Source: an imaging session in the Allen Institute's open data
# A motor cortex neuron that was paid to fire, and came to fire after being paid

One neuron in a mouse's motor cortex was wired to a water spout. Whenever the cell brightened, the spout stepped toward the mouth. Within about fifteen minutes the spout was arriving in half the time, which looks like a mouse learning to drive a cell on demand.

The cell tells a different story. On watered trials its bursts became no more frequent during the seconds when they could move the spout. They doubled just after the mouse had been given water, when the spout had nowhere left to go. The cell also fell quiet as the mouse began to lick, so the spout slowed when she reached for it early. And twice the water was switched off while the task kept running, which helps separate what this patch of cortex does about licking from what it does about reward.

## The circuit and the experiment

Motor cortex helps prepare and steer movements, and neurons in its upper layers can be trained one at a time. In a larger study of this task, mice improved within minutes, the chosen neuron's activity rose about 2.2-fold by the fortieth trial, and surrounding cells changed less (bioRxiv preprint, 2026, PMC12991118).

Here a five-month-old female was imaged 125 µm deep in primary motor cortex, near the top of layer 2/3. Her neurons carried the red calcium indicator jRGECO1a, which brightens when a cell fires (PLoS One, 2018, PMC6181368). She had also been injected to label noradrenaline axons, but the signals described here are taken to be cortical, and no claim is made about noradrenaline.

Forty hand-picked sites were followed about 19 times a second for 36 minutes. Twenty-two were roughly the size of a cell body, including the "conditioned neuron" that drove the spout. The other 18 were smaller and may be dendrites or edges of cells. The 39 sites that drove nothing are called its neighbours.

On each trial the spout withdrew and a tone sounded. The conditioned neuron then had 10 seconds to bring the spout 6 mm forward, in about nine steps, by exceeding a brightness threshold that never changed. The first lick after arrival, the "collecting lick", released water. The mouse seemed familiar with the apparatus, collecting within about 0.1 seconds from the start.

Of 259 trials, 51 were dry, in blocks of 21 and 30. Below, "early" means the first 40 trials and "late" means the 106 watered trials after the first dry block. Activity is given as percent above a cell's resting brightness, its low level over the surrounding two minutes. A "burst" is a peak at least 50% above rest. All numbers without a citation come from this one session.

## 1. The spout sped up mainly because the cell's resting level rose

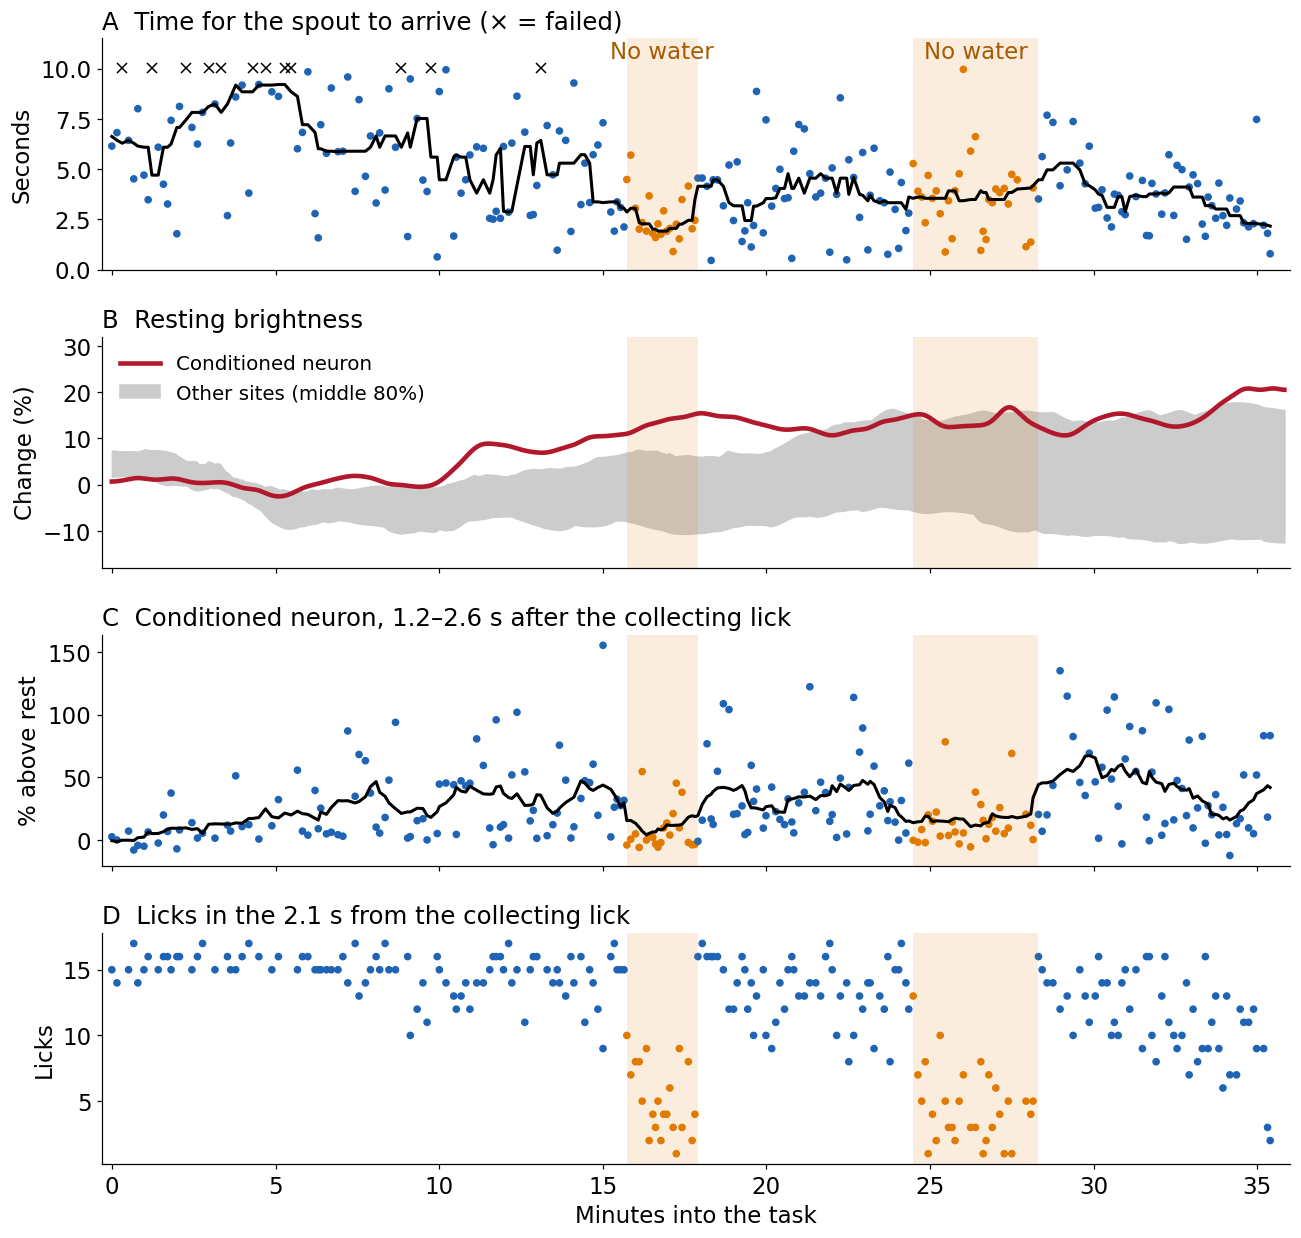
The median time to bring the spout in fell from 7.3 seconds early to 3.6 seconds late (panel A; blue trials had water, orange were dry). Nine of the first 40 trials failed. None of the last 175 did.

Yet while the spout could be moved, the conditioned neuron burst 7.6 times a minute early and 7.1 times late. The uncertainty allows an increase of about a third, but not a doubling. Nor did the cell time its output to the tone. On late trials it dimmed from 30% above rest in the second before the tone to 15% one to two seconds after it.

What rose was its resting brightness, by 14% (panel B). The threshold lay so close to rest that small flickers, measurement noise included, could cross it, and the share of trial time spent above it went from 19% to 35%. When the cell's activity was replayed through the spout's control rule, removing the slow rise removed from about half to nine-tenths of the improvement. Adding the rise to the early activity gave a median trip of 3.8 seconds, close to late performance.

The rise could be steady background firing, which would be a real way to solve the task, or a slow optical change. The typical neighbour rose only 3%, so the whole field did not simply brighten. But three neighbours rose more than the conditioned neuron, and the focus drifted slightly. Even at its quietest, during licking, the cell was 6% brighter late than early. A mixture of firing and drift is likely, so faster trials alone do not prove learning here.

## 2. A new burst grew after drinking

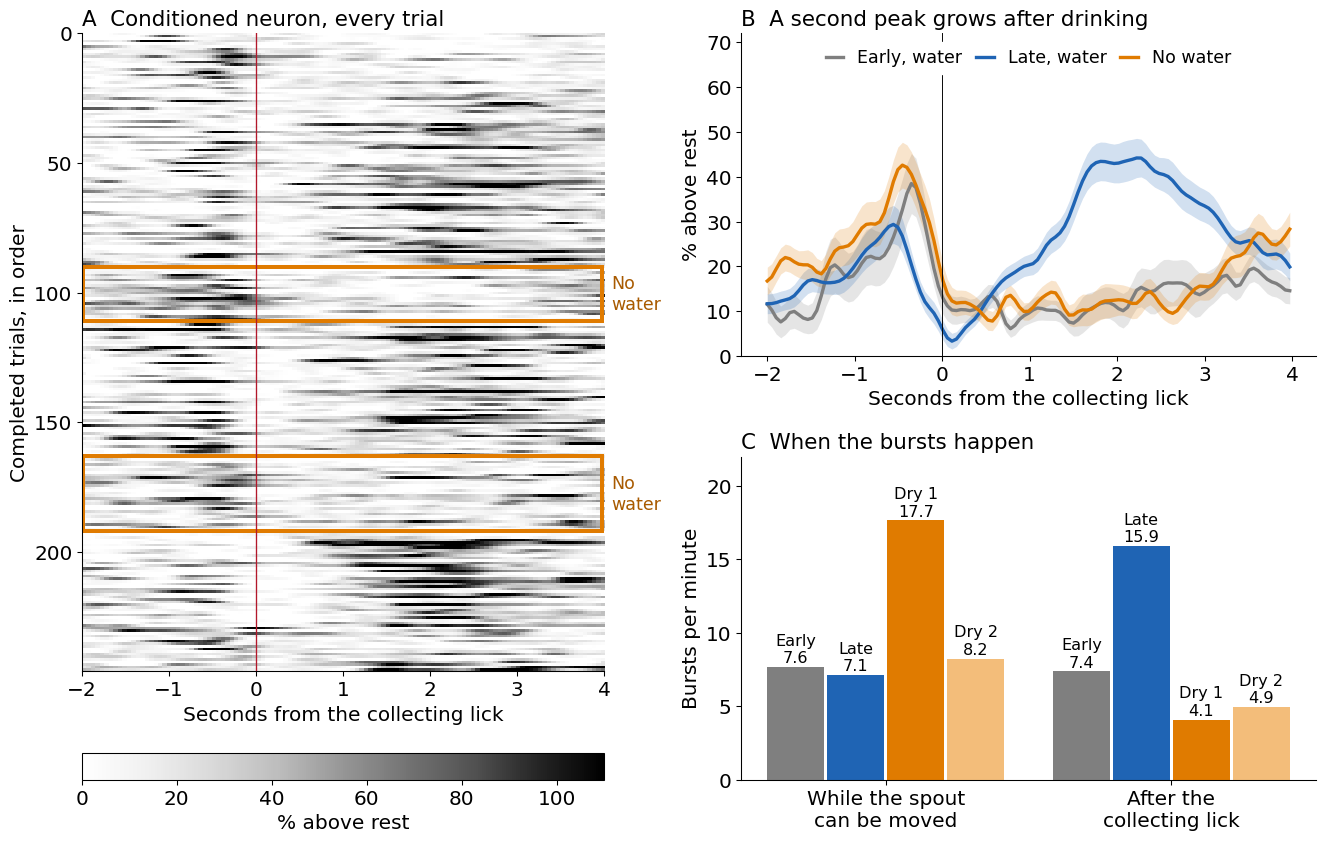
On average, the conditioned neuron peaked about half a second before the collecting lick throughout the session. That peak is expected, since the spout moves when the cell is bright. The second peak, about two seconds after the water, was new.

Between 1.2 and 2.6 seconds after the collecting lick, the cell averaged 12% above rest early and 39% late. The response was absent in the first ten trials and had reached 32% by trials 41 to 50, about seven minutes in. Bursts after the collecting lick went from 7.4 to 15.9 a minute and followed about half of late rewards.

This growth was largest in the cell that controlled the spout. It gained 27 percentage points, against 13 for the nearest rival among its neighbours. Most neighbours were dim at that moment, so stray light from them cannot explain it. Neither can slow drift, because the response is measured against the current resting level. It was also the same size, 38%, at moments when the brain was nearly still.

The mouse did shorten her drinking, which early on always ran to the end of the trial, and the cell was most active once licking stopped. That explains only part of the growth. On trials where she was still licking at full speed, the response nonetheless rose from 11% to 29%.

The burst did her little obvious good. The next trial waited for the cell to quieten, so the pause after reward averaged 3.9 seconds with a burst and 3.0 without. Larger responses were followed by slightly quicker trials (correlation −0.19 with trip time), perhaps just because activity lingered past the tone.

The larger study found that activity between reward and the next trial is modulated as drinking ends, and that connection changes during learning concentrate in neurons active then. One guess is that this neuron was recruited into that between-trial population. That would be atypical, since conditioned neurons there gained activity mainly just before reward, with a lingering tail. With only one conditioned cell, a coincidental change in how the mouse finished drinking cannot be excluded.

## 3. That burst followed water, especially water she had been licking for

In the dry blocks the late response fell back to 12%, its early level, and it returned after each block. Merely stopping licking did not produce it. In the second after a lick bout ended, the cell averaged 49% above rest if the bout had yielded water and 15% on dry trials.

Water alone was not the whole recipe. The mouse often licked at the approaching spout before it could pay. On late trials with such premature licking, the response after water was 52% (62 trials). Without premature licking it was only 20% (44 trials). Premature licking was followed by just 13% on early trials (26 trials) and 12% on dry ones (16 trials), where it was much briefer.

The cell tended to burst either before the water or after it. It burst just before collection on 28 of the 44 late trials without premature licking, but only 9 of the 62 with it. Fatigue from that burst is at most a partial explanation. Among trials lacking one, the response after water was still 54% with premature licking and 30% without.

The large burst was therefore most likely when three things coincided: some minutes in the task, an early attempt to drink, and water. A plausible mechanism is a rebound, in which a cell held down through a long spell of licking fires as the inhibition lifts. Paid bouts of 20 or more licks did end in the largest responses, 72%. But among bouts of 8 to 15 licks, 30 paid ones ended at 37% and eight unpaid ones at 6%, so length is probably not enough. Water may matter as a reward or as a trigger for swallowing, besides prolonging licking.

## 4. Starting to lick turns the neighbours on and the conditioned neuron off

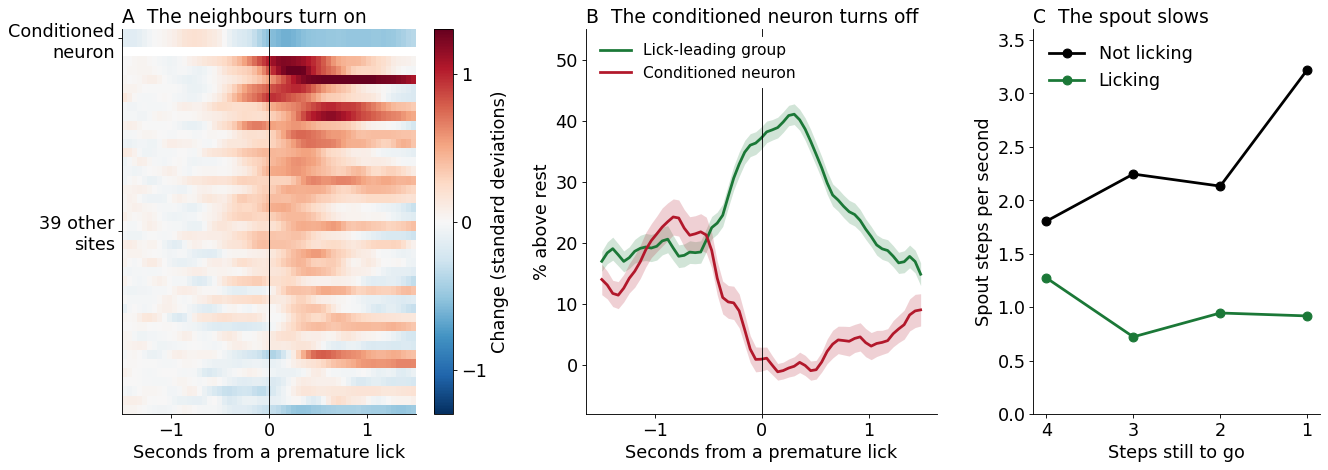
Premature licks show the circuit acting with no water involved. Across 189 such bouts, 26 of the 39 neighbours brightened at the start, and 14 were already rising before the tongue touched the spout.

Five sites picked out in the first 102 trials, the "lick-leading group", kept their lead in the rest of the session (panel B). They began rising about 0.4 seconds before contact and were halfway to their peak about 0.25 seconds before it. Other cells followed. One reached half its peak only 0.6 seconds into the bout, and it was among the few that stayed active through drinking. The sensor detects only contact, so the lead may include jaw opening and licks that fell short.

The conditioned neuron did the opposite. It averaged 16% above rest while the mouse waited without licking, and 0% during premature licking. Its bursts dropped from about 10 a minute to fewer than one. It was dimmer during licking in 108 of the 116 trials that contained both states.

This had a price. Over the last four steps of its trip, the spout advanced 2.1 steps a second when she was not licking and 0.9 when she was (panel C). She licked prematurely on 62% of trials.

Licking shifts the brain by about a micrometre, which could dim a cell artificially. But the difference remained, 1% against 16%, when the shift was under 0.6 µm. The cell's fall just before contact is harder to interpret, because it partly reflects the fading of whatever activity brought the spout within reach.

The drive that starts licking may inhibit this cell, perhaps through local interneurons, or the cell may follow some other movement that stops when licking starts. In another task, briefly lowering activity in the mouth region of sensorimotor cortex helps mice withhold premature licks (Neuron, 2021, PMC8285666). For this particular neuron, holding the tongue would probably have been a useful strategy.

## 5. The neighbours' apparent reward response does not need the reward

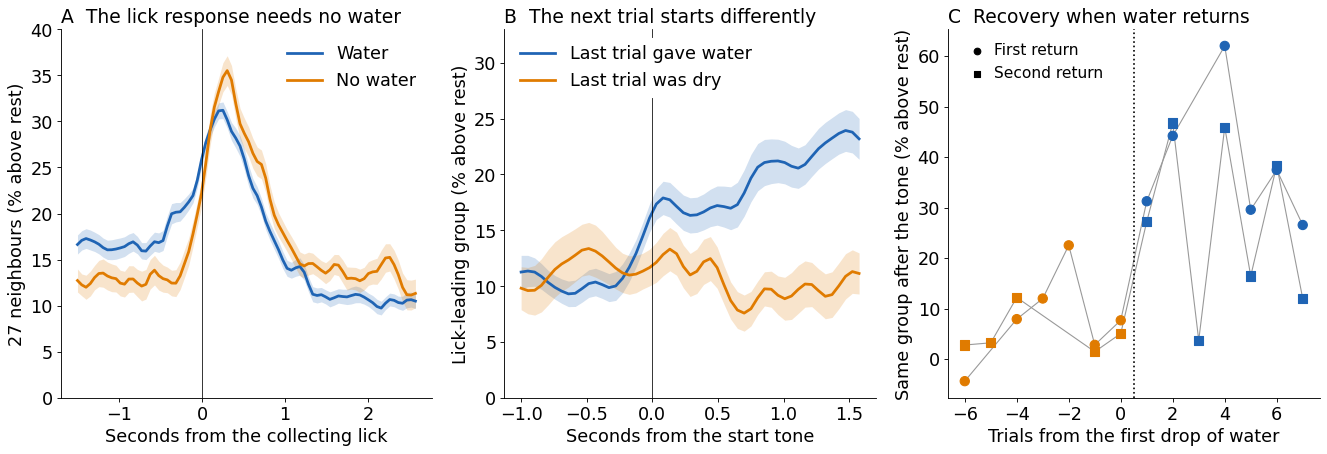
At the collecting lick, 27 of the 39 neighbours brightened, peaking after about 0.2 seconds. In an ordinary session this could pass for a reward signal. But it averaged 29% above rest with water and 31% without (panel A), and much the same sites carried it (correlation 0.86 between the two patterns).

It followed the action more than the spout. On eight trials the mouse waited over 1.5 seconds before collecting. These sites stood at 11% when the spout arrived and 27% when she finally licked.

The response was also brief. Between 1.2 and 2.6 seconds into a drink, 22 neighbours had fallen below their level before the lick and only four were above it. This population mostly marks the launch of a bout. That fits a division of labour in which cortex starts and aims licking while the brainstem keeps the rhythm.

The neighbours distinguished water from no water mainly after about a second. Judged on separate trials, their pattern ranked a wet and a dry trial correctly about 60% of the time around the peak and about 80% later, where 50% is chance. By then the licking itself differed. Some motor cortex neurons in monkeys fire extra when reward fails to come (PLoS One, 2016, PMC5001708). Here the first dry trial of each block, the most surprising one, produced no enlarged peak. Three sites were about twice as active 0.4 to 1.1 seconds after an unpaid lick, but that is also when she broke off licking.

These counts include light from surrounding fibres. Only seven of the 27 sites clearly exceeded the glow shared across the field, so the number of individual cells responding may be well below 27.

## 6. Recent water shapes how the next trial begins

After a watered trial, the lick-leading group climbed as the next trial opened, reaching 20% above rest between 0.5 and 1.5 seconds after the tone. After a dry trial it stayed flat, at 9% (panel B). All five sites leaned the same way, though one cell supplied about half of the difference. The difference was absent just before the trial began. It remained, 19% against 9%, on trials where the tongue had not yet touched the spout.

Recovery was immediate (panel C). On the trial that ended each dry block, before the mouse could know water was back, the group reached 8% and 5%. One drop later it reached 31% and 27%. There were only two such returns, and single trials vary widely.

Water did not guarantee the climb. Over the last 20 trials, all watered, the group reached only about 12%, as her drinking waned.

These cells may carry readiness to drink, which needs both recent water and thirst. Unseen mouth movements or general arousal could produce the same pattern. On watered trials, stronger early activity in this group went with a slightly dimmer conditioned neuron (correlation −0.22), but did not predict how long the trip would take (0.01).

## 7. Without water the licking collapsed, but the spout kept coming

The mouse clearly noticed the dry blocks. Her licks in the two seconds after collection fell from a median of 13 to 4, and her delay to collect doubled from 0.13 to 0.28 seconds. The conditioned neuron nevertheless brought the spout in on all 51 dry trials.

The first dry block was in fact about the fastest stretch of the session. Trips took a median of 2.3 seconds, against 4.1 in the surrounding trials. Only here did the cell look like a trained controller. It burst 17.7 times a minute during trials, and its average activity peaked about 1.75 seconds after the tone.

It is tempting to conclude that removing water removed the licking that held the cell down. But five quick trials came just before the water stopped, although the first two dry ones were slow again. More tellingly, the second dry block reduced licking just as much, yet gave ordinary trips of 3.7 seconds and 8.2 bursts a minute.

The first block may have been a passing strategy, or the surge of effort that often follows the withdrawal of a reward. Continued success without water is weak evidence of persistence, because by then the raised resting level was doing much of the work.

## 8. The conditioned neuron's closest partner barely follows the task

Only three neighbours showed no clear session-wide response to trial onset, licking or drinking. Two were tiny, noisy sites.

The third was the size of a cell body, and it was the conditioned neuron's closest companion. Their activity correlated at 0.27, against at most 0.06 by chance, and the link held in every quarter of the session. By contrast, 34 of the 39 neighbours correlated negatively with the conditioned neuron, mostly weakly.

The partner's average after drinking barely grew, yet it echoed the conditioned neuron's bursts wherever they fell. It rose 7 percentage points with bursts during trials and 9 with bursts after water, each about an eighth of the conditioned neuron's own rise.

The pair may share an input related to something unmeasured, such as posture or a forelimb movement. The two sites do not seem to overlap, but stray light from the conditioned neuron or its dendrites could also produce so small an echo.

## What this patch of cortex appears to do

Most of the sampled tissue is organised around beginning to lick. Part of it becomes ready when water has recently come and leads tongue contact by a few tenths of a second, and most subsides once drinking is under way. The neuron chosen to earn the water belongs to a small minority with the opposite schedule.

Over half an hour that neuron changed in two ways. Its resting level crept up, for reasons that may be partly optical, and this accounts for about half or more of the better performance. It also gained a large burst after drinking, at a moment when bursting could not move the spout. If conditioning caused that burst, then reward strengthened the cell's activity where the existing circuit allowed it, in the release after a drink, more than where the task required it. That remains a hypothesis from one cell in one mouse.

